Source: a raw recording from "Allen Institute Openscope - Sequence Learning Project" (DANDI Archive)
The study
Head-fixed mice on a running wheel passively watch three 2 s greyscale natural movie clips (A, B, C) while two-photon microscopy images four visual cortical areas at two depths each. It asks whether cortical neurons come to predict a learned sequence, and whether this is common to several areas.

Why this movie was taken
It is one of many recordings made before, during and after sequence training, not chosen for what it shows. Awake male mouse 680787 (100 days old, Cux2-CreERT2;Camk2a-tTA;Ai93) is in a training session, with no earlier one on record, 23 min in, at repeats 225-235 of 500. Area LM, 255 µm deep; GCaMP6f in upper-layer excitatory neurons brightens when a cell fires. Left: fluorescence, fixed contrast. Right: same field as dF/F against each pixel's median in this clip, 0% (black) to +45% (white), so steady brightness is removed; flickering speckle is noise. Clips run back to back: A starts at 0.7 s, B at 2.7 s, C at 4.7 s, repeating about every 6 s. The mouse runs throughout, at 31-41 cm/s (3 s means). 142 frames over 59.26 s (about 0.42 s apart), each averaging 4 raw frames; motion-corrected by the authors, smoothed; 1.21 µm pixels. Single plane.

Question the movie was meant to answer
Which cells, if any, change in brightness, when, and is there any relation to the clips?

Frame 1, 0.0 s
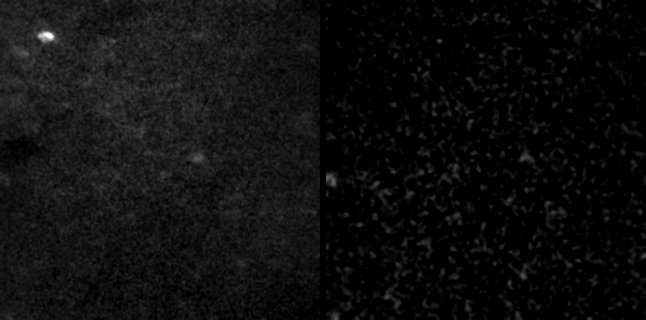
These are excitatory neurons in the upper layers of LM, a higher visual area that receives much of its drive from V1, seen in one thin plane of an awake, running mouse. When a neuron fires, calcium enters through voltage-gated channels and binds GCaMP6f, so its soma brightens within a fraction of a second and fades over roughly a second; single spikes may go undetected. Upper-layer cells are known from other work to fire sparsely, each driven by particular features, and running often raises their gain. The test here is whether any cell fires at a consistent point in the A-B-C cycle, which recurrent or feedback input could come to anticipate after hundreds of repeats.

At this moment, late in clip C, the population is mostly quiet. One soma is very bright in raw fluorescence yet blank in dF/F, so it is at or below its own median; it may hold high resting calcium or much indicator, or be unhealthy. A dimmer cell near the centre of the field sits slightly above its median, as does a spot at the edge nearest the dark patch, probably a blood vessel's shadow. Both could be weak or decaying transients, but one frame cannot separate them from noise. Most other neurons are hidden in diffuse neuropil signal.

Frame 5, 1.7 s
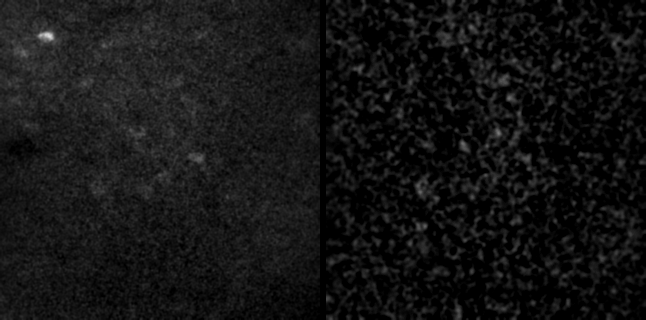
One neuron, left of the field's centre and a little below it, fired in the last moments of clip C and then fell quiet. Its soma was at baseline at 0.0 s, stood far above its median at 0.4 s (about +30%), was mostly faded by 0.8 s, just after A began, and was close to the noise by 1.3 s. So fast a rise and fall suits a short burst of spikes, with calcium then pumped out and unbinding from GCaMP6f. The cell may be driven by a feature late in C, or be anticipating A; a single firing could equally be spontaneous or related to running, so the next C-to-A transition is the test.

The brightest soma is blank in dF/F, but its raw fluorescence falls steadily, by about a fifth between 0.0 and 1.7 s. That is how calcium clears after firing, so this neuron was probably active before the recording began; its blank dF/F means only that it is below a high median.

During A no cell matches the late-C burst. A few somata are weakly raised at 1.3 and 1.7 s, and dF/F is slightly higher across the field by 1.7 s, perhaps from neuropil activity, though a small focal shift could do the same. The edge spot seen at 0.0 s did not last.

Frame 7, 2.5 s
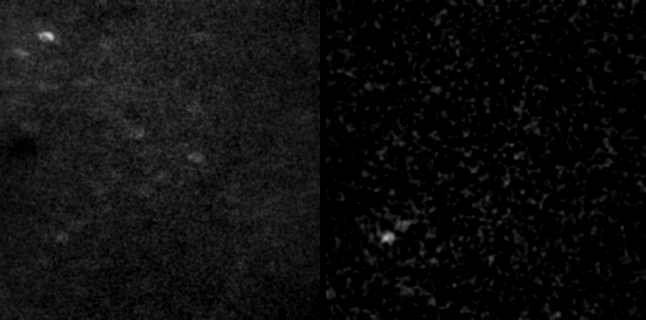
Two neurons fire in turn during the second half of clip A, one after the other rather than together, as expected of a sparse code. At 2.1 s a soma just below the field's centre rises modestly above its median, and by 2.5 s it is back in the noise, so it probably fired only a few spikes. At 2.5 s a different neuron, low and toward the left edge, jumps from baseline in one frame to the strongest dF/F of this interval, and its soma now stands out in raw fluorescence too. A weaker patch beside it could be a second cell, or its own dendrite or nearby neuropil.

This second response comes about 0.2 s before B begins. It may reflect late-A features or anticipation of B, but one pass cannot tell these from chance. The next A-to-B transition, near 8.7 s, is its test.

The slight field-wide rise at 1.7 s is gone, so it was brief, whether neuropil activity or focus.

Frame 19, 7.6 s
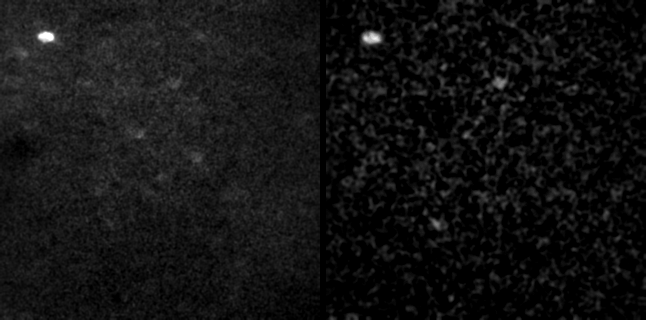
The brightest soma begins firing strongly around the onset of clip C. Its raw fluorescence had been falling since the recording began, reached its lowest near 3.8-4.2 s, in B, turned up in the frame at 4.6 s that spans C's onset, and saturates dF/F by 5.0 s. The signal drops at 5.5 s, recovers by 5.9 s and is still high at 7.6 s, well into A. GCaMP6f would fade sooner after a single burst, so this neuron is probably firing repeatedly, and its high resting fluorescence does not mean an unhealthy cell. Drive from C's opening fits, and the decay seen from 0.0 s may be the tail of a response to the previous C; running or internal state could still be the cause.

The late-C neuron fires again on time: from near baseline at 5.9 s its soma jumps at 6.3 s to almost the height seen at 0.4 s, about 0.4 s before A, and the weak patch left at 6.7 s is the decay of that burst. Two matching passes favour a clip link.

Other neurons fire briefly in turn: one left of centre at 4.2 s, one just right of centre at 5.0-5.5 s, a ring-like soma above centre-left at 5.9 s, and one above centre at 7.6 s. The lower-left cell from late A is nearly faded by 3.4 s.

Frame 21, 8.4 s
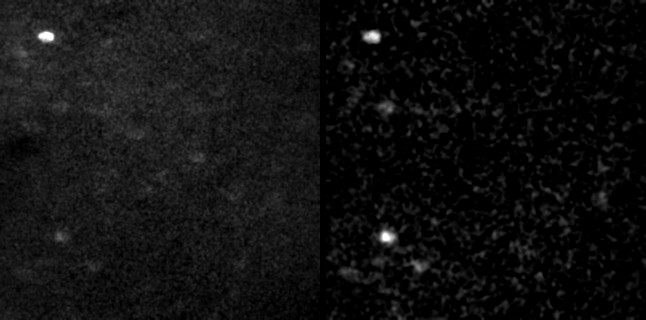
The lower-left neuron appears to fire again at the same point in the cycle, so its response passes its first test. A soma in the place described at 2.5 s is at baseline at 8.0 s, then near the top of the dF/F scale at 8.4 s, late in A and about 0.3 s before B. Two passes roughly 6 s apart favour clip-locked firing over spontaneous activity, though chance remains possible. Late-A features reaching LM through V1 would be the simplest cause; because B always follows A here, anticipation of B would look the same.

Weaker patches again lie near it, and a soma in the upper left also rises modestly at 8.4 s. These could be neighbours sharing input, but they need a repeat. The cell above centre has faded by 8.0 s, suiting a brief burst.

The brightest soma fires afresh rather than merely staying bright: its signal climbs to saturation at 8.0 s, about 1.3 s into A, and is lower again at 8.4 s. In the previous A its calcium was only decaying, so this firing in A is not a fixed response to the clip, even if its first burst came at C's onset.

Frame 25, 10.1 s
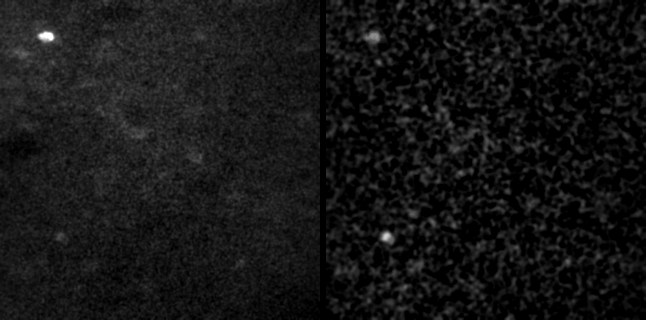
The lower-left neuron's late-A response outlasts the clip this time. Its soma is still saturated at 8.8 s, just after B begins, then dims by 9.2 s but stays clearly above its median at 10.1 s. In the previous cycle it had nearly faded 0.9 s after its jump, so it probably fired more spikes here, some during B. Its timing repeats better than its response size, as is common for cortical cells: in V1, activity evoked by a repeated movie keeps its timing while its gain varies [PMC8397750].

The patch below and to its right is probably a second neuron. It brightens at 9.2 s while the first cell dims, then is nearly lost in noise by 10.1 s; a dendrite of the first cell should have followed it down. Whether it prefers early B needs another pass.

The brightest soma falls by almost half between 9.7 and 10.1 s but is still about 20% above its median, so the firing that began around C's onset and ran through A is winding down in B. dF/F rises diffusely at 10.1 s, yet the soma's loss of signal suits calcium clearance after its last spikes, and brief neuropil activity is the likelier source of the diffuse rise.

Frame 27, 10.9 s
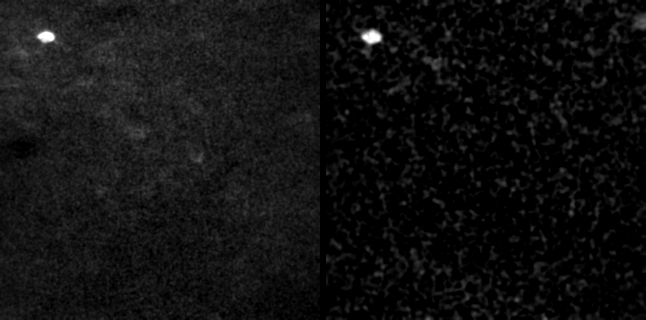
The brightest soma fires again at the B-to-C transition. It is close to its median at 10.5 s, late in B, then saturates dF/F at 10.9 s, about 0.2 s after C begins. The previous rise also started as C opened, between 4.6 and 5.0 s, so both transitions seen so far brought strong firing. Visual drive from C's opening, late-B features or anticipation of C could each explain this; its firing in A at 8.0 s shows that something else, perhaps running or internal state, also drives the cell or sets how long it stays active.

Its near-baseline signal at 10.5 s, after the diffuse rise at 10.1 s has gone, supports a real pause in firing.

The lower-left neuron is nearly at baseline by 10.5 s and lost in noise by 10.9 s, so its late-A-to-B episode has ended.

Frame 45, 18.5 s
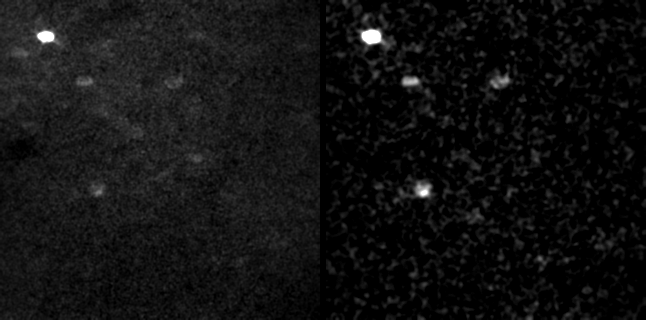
The late-C neuron, left of and slightly below centre, now passes its test. It stands well above its median at 12.2 s, peaks at 12.6 s just before A, and fires strongly again at 18.5 s, both near the end of C; by 13.4 s, in A, it had faded. With 0.4 and 6.3 s, that is a burst in the last half second or so of every C sampled, though anticipation of A would look the same as drive by late-C features.

The brightest soma makes its third jump at C onset, from baseline at 16.4 s to saturation in the frame that begins with C at 16.8 s. That strengthens a link to the B-to-C transition. It also fires at other times: it was almost at baseline by 12.2 s, saturated again at 12.6 s in late C and rose once more at 13.4 s in A. This time it remains saturated at 18.5 s.

The lower-left neuron is less reliable than I suggested: it stays at baseline across the A-to-B transition near 14.7 s.

The soma above centre fires early in both C clips, at 11.3 and 17.2 s, and again at 18.5 s. An upper-left soma is raised at 12.2-13.4 and 18.5 s, perhaps another late-C cell. One right of centre, active at 12.2-13.4 s, is silent at 18.5 s.

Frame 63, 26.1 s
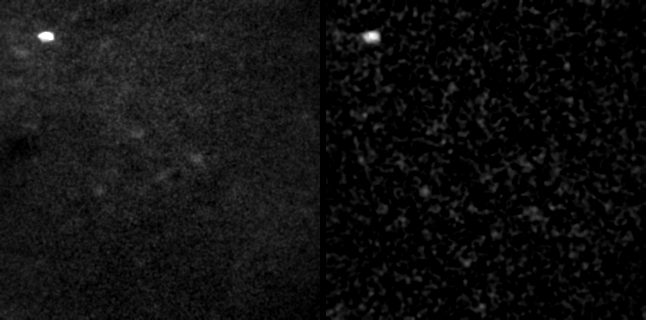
The late-C neuron fires again near the end of clip C. It fades by 19.8 s, stays at baseline through B and most of C, then saturates dF/F at 24.4 s, about 0.4 s before A begins; by 24.8 s it is already decaying, leaving only a faint trace at 26.1 s. Its onset before A in every cycle makes it the most consistent clip-related cell so far, though its amplitude varies.

The brightest soma again responds as C opens, in two steps. It decays through A to baseline by 21.0 s, rises modestly at 23.1 s, about 0.3 s after C begins, nearly fades by 23.5 s, then saturates at 24.0 s and remains raised at 26.1 s. A weak prompt response followed by a second, stronger burst suggests a repeatable drive at C's opening, with state perhaps deciding how much firing follows.

The lower-left neuron is silent at 21.0 s, just after B begins, so its A-to-B response skips another cycle. The upper-left soma, strong again at 19.3 s, is only weakly raised at 24.4 s. A cell above centre, active at 18.5-19.8 s with a peak about 0.5 s into A, is quiet at 24.8 and 26.1 s.

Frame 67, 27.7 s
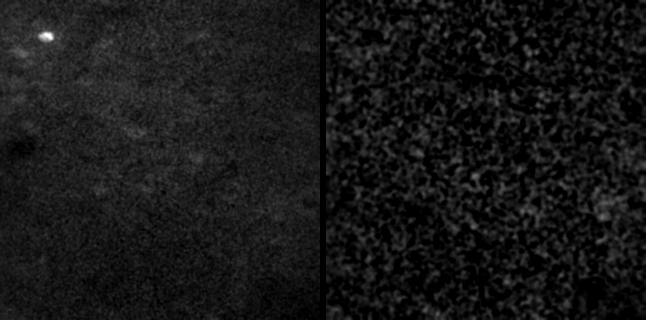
The brightest soma stops firing late in clip A: it is far above its median at 26.1 s, weak at 26.5 s and close to baseline through 27.7 s, as expected when calcium is cleared and GCaMP6f unbinds. It has now been near baseline for at least part of B in every cycle sampled, so its quiet phase may be as informative as its firing around C.

The lower-left neuron stays silent across the whole A-to-B transition, a third cycle without a clear response. Its two early responses may therefore have been chance or state-dependent, or its response may have adapted; clip-locking is not established.

Other cells fire briefly. At the left edge above the dark patch, a soma with a short process, probably a dendrite, lights up at 26.5 s, has a second patch beside it at 26.9 s and fades by 27.3 s. A cell right of and below centre is active at 26.9-27.3 s, in early B, then nearly gone. dF/F rises diffusely, building over about a second to 27.7 s. The brightest soma dims meanwhile because its calcium is still clearing, so slowly rising neuropil activity is the likelier source, though a small focal change cannot be excluded.

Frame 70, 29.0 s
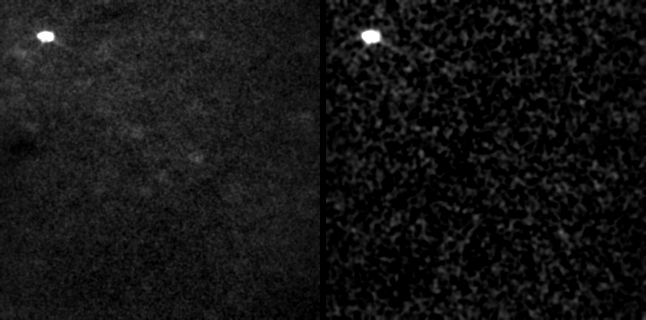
The brightest soma fires strongly again as clip C opens. It is at baseline through late B, at 28.2 and 28.6 s, then saturates dF/F in a single step at 29.0 s, about 0.2 s after C begins. A faint process leading away from it brightens too, probably a dendrite filling with calcium as spikes spread back from the soma. A rise at C onset has now come in all five B-to-C transitions sampled, weakly at first in the fourth. That favours a link to C's opening over chance, with state perhaps affecting strength and duration. Visual drive is the simplest cause; because the rise becomes clear only once C is on, nothing here calls for anticipation, although frame averaging blurs the exact onset.

In late B, weak patches left of and right of centre, both below it, appear at 28.2 s, and another on the left at 28.6 s. The left patch at 28.2 s lies on the late-C neuron, so that cell may fire a few spikes outside C. Each lasts about one frame, so all may be brief firing or noise. The diffuse rise at 27.7 s has only partly subsided.

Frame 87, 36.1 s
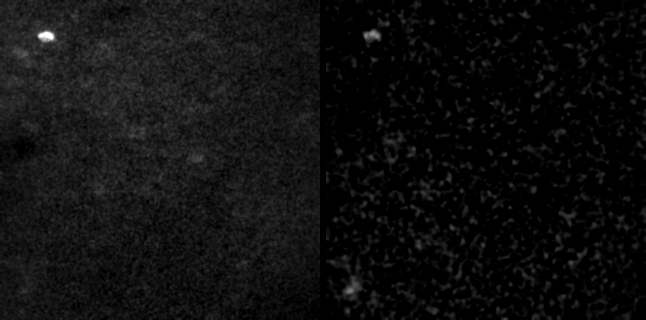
The brightest soma answers this C with a small prompt rise and then a stronger one. It saturates dF/F through the previous C (to 30.7 s), fades in A and is at baseline by 32.8 s; its raw signal steps up at 34.9 s, as C opens, and it reaches about +34% at 35.7 s before falling to a modest level at 36.1 s. The link to C's opening survives, with gain and duration varying, perhaps with internal state.

During B, several neurons fire together, unlike most earlier activity. A soma just below centre rises at 32.8 s and saturates at 33.6 s, when a neuron abutting the brightest soma and another below and to its left join it. As these fade, a soma left of and slightly above centre is active from 34.0 to 34.9 s, late in B. The falling signals suit short bursts. Shared input or a brief change in state could recruit these cells; a B preference is untested, and the first is not the cell seen at 2.1 s, which lay nearly 30 µm away.

The late-C neuron fires weakly again at 30.3 s. A patch low on the left at 36.1 s, in C, lies some 75 µm from the lower-left neuron, so it is a different cell.

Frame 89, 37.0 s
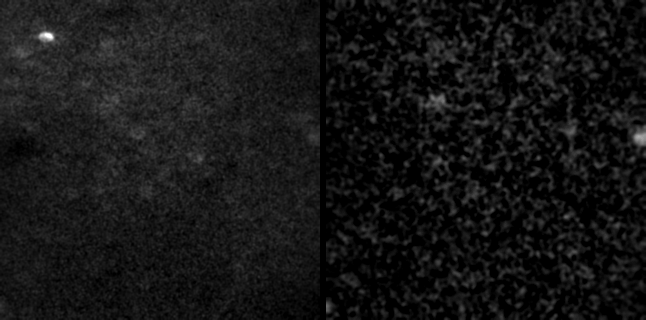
The late-C neuron, left of and slightly below centre, fires again on cue. Its soma is near baseline at 36.1 s, clearly above its median at 36.6 s, just before A begins, and lost in noise by 37.0 s, so it probably fired only a few spikes. Firing near the end of C has now recurred in every cycle sampled, making this the best-supported clip-related cell, though late-C drive and anticipation of A still look alike.

The brightest soma's C response ends here, fading at 36.6 s and at baseline by 37.0 s; whatever prolonged its earlier firing into A is absent this time. The low-left patch fades in parallel.

As A opens, a soma at the right edge brightens, strong in both views at 37.0 s, while one above and left of centre, probably the ring-like cell of 5.9 s, rises weakly. dF/F also rises diffusely. The brightest soma's raw signal declines smoothly as its calcium clears, so it gives no sign of lost focus, and a brief surge of activity in the local neuropil is the likelier reading. The right-edge response needs a repeat before it can be tied to A's onset.

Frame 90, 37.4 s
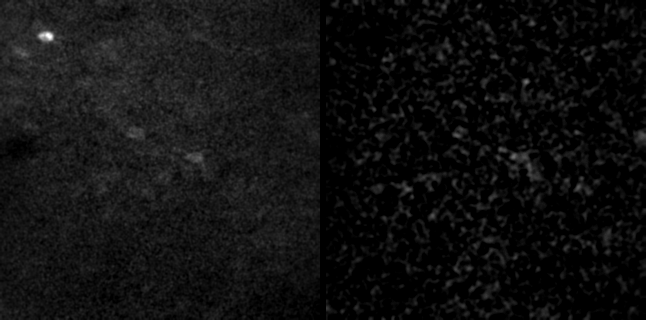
The population returns to near-silence about 0.6 s into clip A. The right-edge soma falls from strong to faint within one frame and the cell above and left of centre is lost in noise, so neither kept firing; a fall this fast is within reach of GCaMP6f after a very short burst. The diffuse dF/F rise reverses in the same step, so the surge across the field lasted under a second. The brightest soma simply goes on losing raw fluorescence as calcium clears, so nothing in it points to a return of focus, and whether the right-edge cell reacted to A's onset still needs another pass.

A soma just right of the field's centre, with a short process running down and away from it, probably a dendrite, rises slightly above its median. It may have fired a few spikes. The late-C neuron stays quiet, so its latest event was brief.

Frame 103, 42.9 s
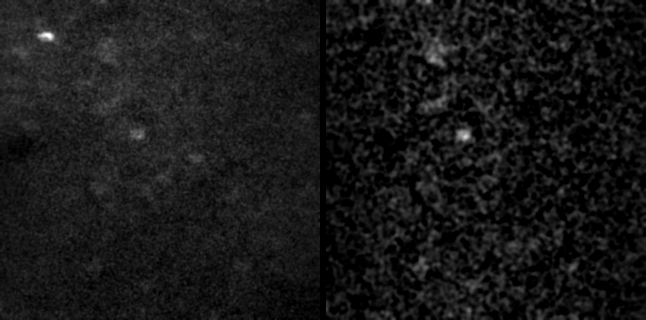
The late-C neuron fires clearly again: it is at baseline at 42.0 s, about 27% above its median at 42.4 s, some 0.4 s before A, and fading at 42.9 s. The brightest soma again ties its firing to C, as a short episode. It is at baseline in late B (40.3 s), turns up as C opens at 40.8 s, peaks near the top of dF/F by 41.2 s, is faint at 42.0 s and blank at 42.9 s. A brief volley followed by calcium clearance would suffice.

The soma just right of centre that was slightly raised at 37.4 s bursts strongly at 37.8 s, about 1 s into A, and is gone in the next frame. Others take turns: one above and right of centre in late A (38.2 s), a lower-right soma with a process in early B (39.1 s), one left of and slightly above centre in late B (39.9-40.3 s), as at 34.0-34.9 s, one at the left edge in early C (41.2 s) and one low on the left (42.0 s). A top-edge cell is bright at 39.1 s and more strongly at 41.2-41.6 s, so it favours no single clip.

As A opens, a soma left of and slightly above centre brightens, a neighbour of the late-B cell; the weak soma of 37.0 s lay some 50 µm away. The right-edge soma does not repeat, weakening its A-onset link.

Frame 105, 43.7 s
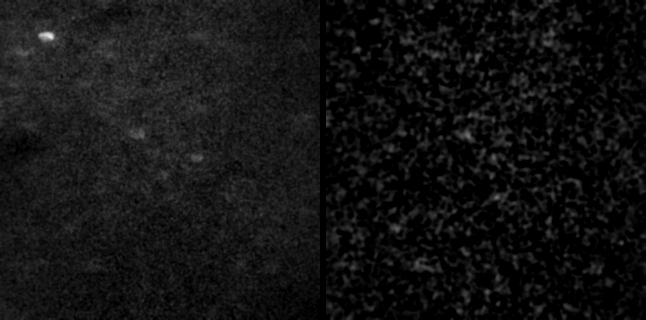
The neuron left of and slightly above centre completes a short burst early in clip A. Its soma is already raised at 42.9 s, about 0.1 s into A, peaks at 43.3 s and is only a weak patch by 43.7 s. The field-wide dF/F drops as this cell brightens, so its peak is real firing rather than a share of the diffuse rise. Faint increases in the same place early in some earlier A clips (18.9, 25.2 and 31.1 s) are near the noise, so a link to A's opening is tentative.

A second soma, low and left, peaks in the same frame and is nearly lost by 43.7 s. It sits where the companion of the lower-left neuron brightened at 9.2 s, not on the lower-left neuron itself, which stays near baseline. Its first event came in early B and this one in early A, so it favours neither clip.

The diffuse patches in the upper left fade without forming a sustained response. The brightest soma is blank in dF/F and still losing raw signal, so its latest C episode was brief.

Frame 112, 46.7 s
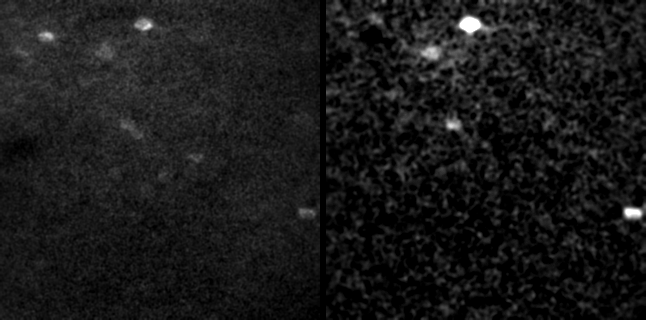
A quiet population gives way to several active neurons at the end of clip B. A soma left of and slightly above centre jumps from baseline to saturation at 46.2 s, about 1.4 s into B, then is dimmer by 46.7 s, as expected of one short burst. This is the cell active at 34.0-34.9 and 39.9-40.3 s, so it has now fired in the second half of three B clips in a row, and a late-B preference is worth testing. It lies just up and left of the neuron that fired in early A, so the two are neighbours.

At 46.7 s, as C begins, a soma near the top, left of the midline, and one at the right edge saturate, with a weaker cell below and left of the first. Both strong cells also stand out in raw fluorescence. dF/F rises diffusely too, mainly in the half of the field holding the top cells, while the brightest soma keeps its raw level and static somata stay in place; real firing with local neuropil activity, perhaps from shared input or a brief state change, fits better than tissue movement. The right-edge cell lies about 90 µm from the one seen at 37.0 s, so it is a different neuron.

The lower-right cell fires again in early B, at 45.0 s and weakly at 45.4 s, as at 39.1 s, and the top-edge cell is faint at 45.4 s. The lower-left neuron again shows no clear A-to-B response.

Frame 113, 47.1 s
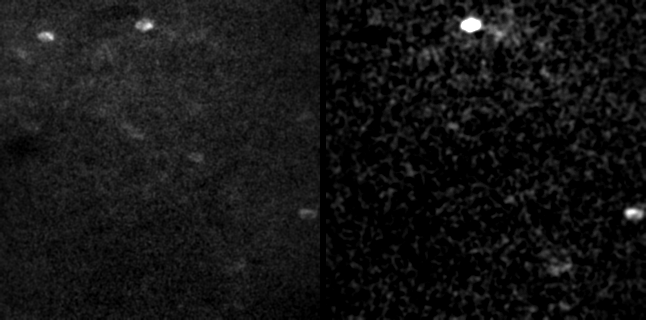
Two neurons keep firing, or hold calcium from a strong burst, as clip C gets under way: the soma near the top and the one at the right edge. Both stay bright in dF/F and distinct in raw fluorescence while the field-wide rise at 46.7 s subsides, so real firing is the better reading. Whether C drives them, or shared input or a brief state change does, needs another C onset.

The weaker cell below and left of the top soma is nearly lost in noise, as is the late-B cell left of and above centre, so they fired briefly. A different patch has appeared on the other side of the top soma, weak so far.

The brightest soma remains blank about 0.3 s into C and its raw signal shows no step beyond noise, so this is the first C onset at which it does not respond. A faint lower-right patch appears some 30 µm from the cell active in early B, so it is probably another cell.

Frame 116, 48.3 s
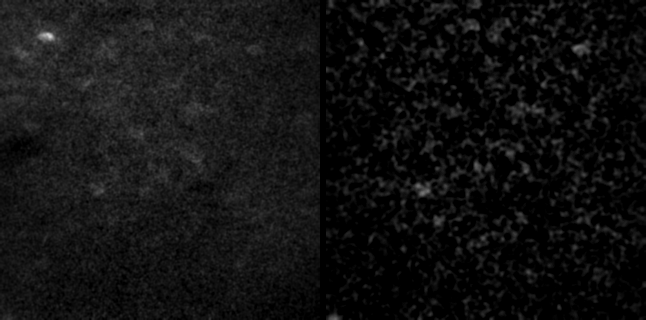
The neuron left of and slightly below centre, which I have called the late-C neuron, fires again at its usual time. A weak patch, visible in both views, appears in its place at 48.3 s, roughly 0.4 s before A, after baseline at 47.9 s. Its small size suits a few spikes, and the next frames must show whether it grows.

The top soma fades over about a second, still strong at 47.5 s, weak at 47.9 s and near the noise by 48.3 s, as expected when calcium is cleared after a burst. The patch on its other side, a different cell from the one active at 46.7 s, peaks at 47.5 s and fades with it, so both may share input. The right-edge soma is lost between 47.1 and 47.5 s. That fall resembles the late-C neuron's own decay after a burst, so GCaMP6f kinetics can account for it. The cell above centre also fires at 47.5 s, early in C as at 11.3 and 17.2 s, and the ring-like cell above and left of centre is weakly raised at 47.9 s.

The brightest soma remains blank about 1.5 s into C with flat raw fluorescence, so it skips this pass; its C response is not fully reliable.

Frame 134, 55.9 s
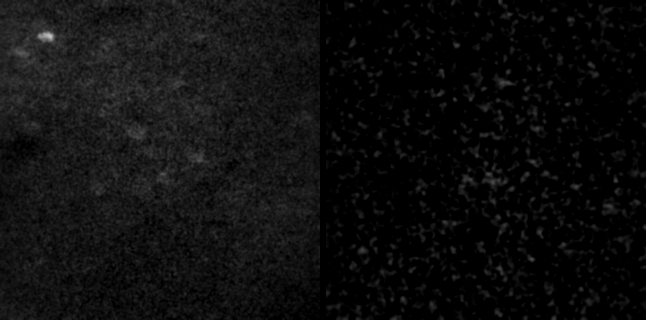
The neuron left of and slightly below centre, my late-C neuron, gives its clearest response of the recent cycles. The weak activity at 48.3 s faded by 48.8 s without growing. The soma then stays near baseline through B and most of C, rises at 54.2 s, about 0.6 s before A, and comes near saturation at 54.6 s, standing out in raw fluorescence too. By 55.9 s it is back in the noise, as expected after one burst. Repeats at this point make chance unlikely, and most of the calcium entered before A appeared, so late-C drive or anticipation of A both remain possible.

The brightest soma responds to C's opening again after its one skip: its raw fluorescence, at its lowest in late B, rises by about two-thirds at 53.0 s, 0.2 s into C, then falls by 53.4 s. It barely shows in dF/F because its median was set by long active spells. The response is now brief; its drive has perhaps adapted or its gain dropped.

Otherwise firing is sparse: a right-edge soma peaks at 49.2 s in early A, in neither place where right-edge cells fired before; a left-edge patch and a cell near centre are weak in late B; a top-edge soma saturates at 53.4 s, in early C as at 41.2 s; and the cell above centre fires at 55.5 s, in A.

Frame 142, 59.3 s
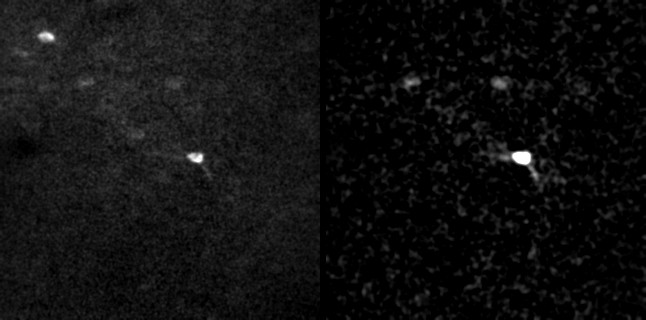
A neuron just right of the field's centre fires hard about 0.5 s into clip C. Its soma goes from the noise at 58.8 s to saturated dF/F at 59.3 s, and processes on two sides light up with it, probably dendrites filling with calcium as spikes spread back. It is the cell that burst at 37.8 s, about 1 s into A, and rose weakly at 5.0-5.5 s in an early C; most C onsets passed without it, so a link to C is unsupported.

The brightest soma responds as C opens: its raw fluorescence, flat through late B, rises by about half at 58.8 s and is only slightly lower at 59.3 s. It stays near blank in dF/F only because its median is high. Firing at C's opening has therefore missed one cycle in this recording, though the later responses are small and short.

Somata above centre and to its left rise modestly at 59.3 s, perhaps sharing input or a brief change in state. Before this, a lower-right cell rises weakly at 57.2 s, early in B. With 39.1 and 45.0 s, it is a tentative early-B candidate.

The recording ends here: firing is sparse and variable in size, but the late-C neuron fired in every C and the brightest soma at nearly every C onset. Anticipation remains untested because clip order never changes.

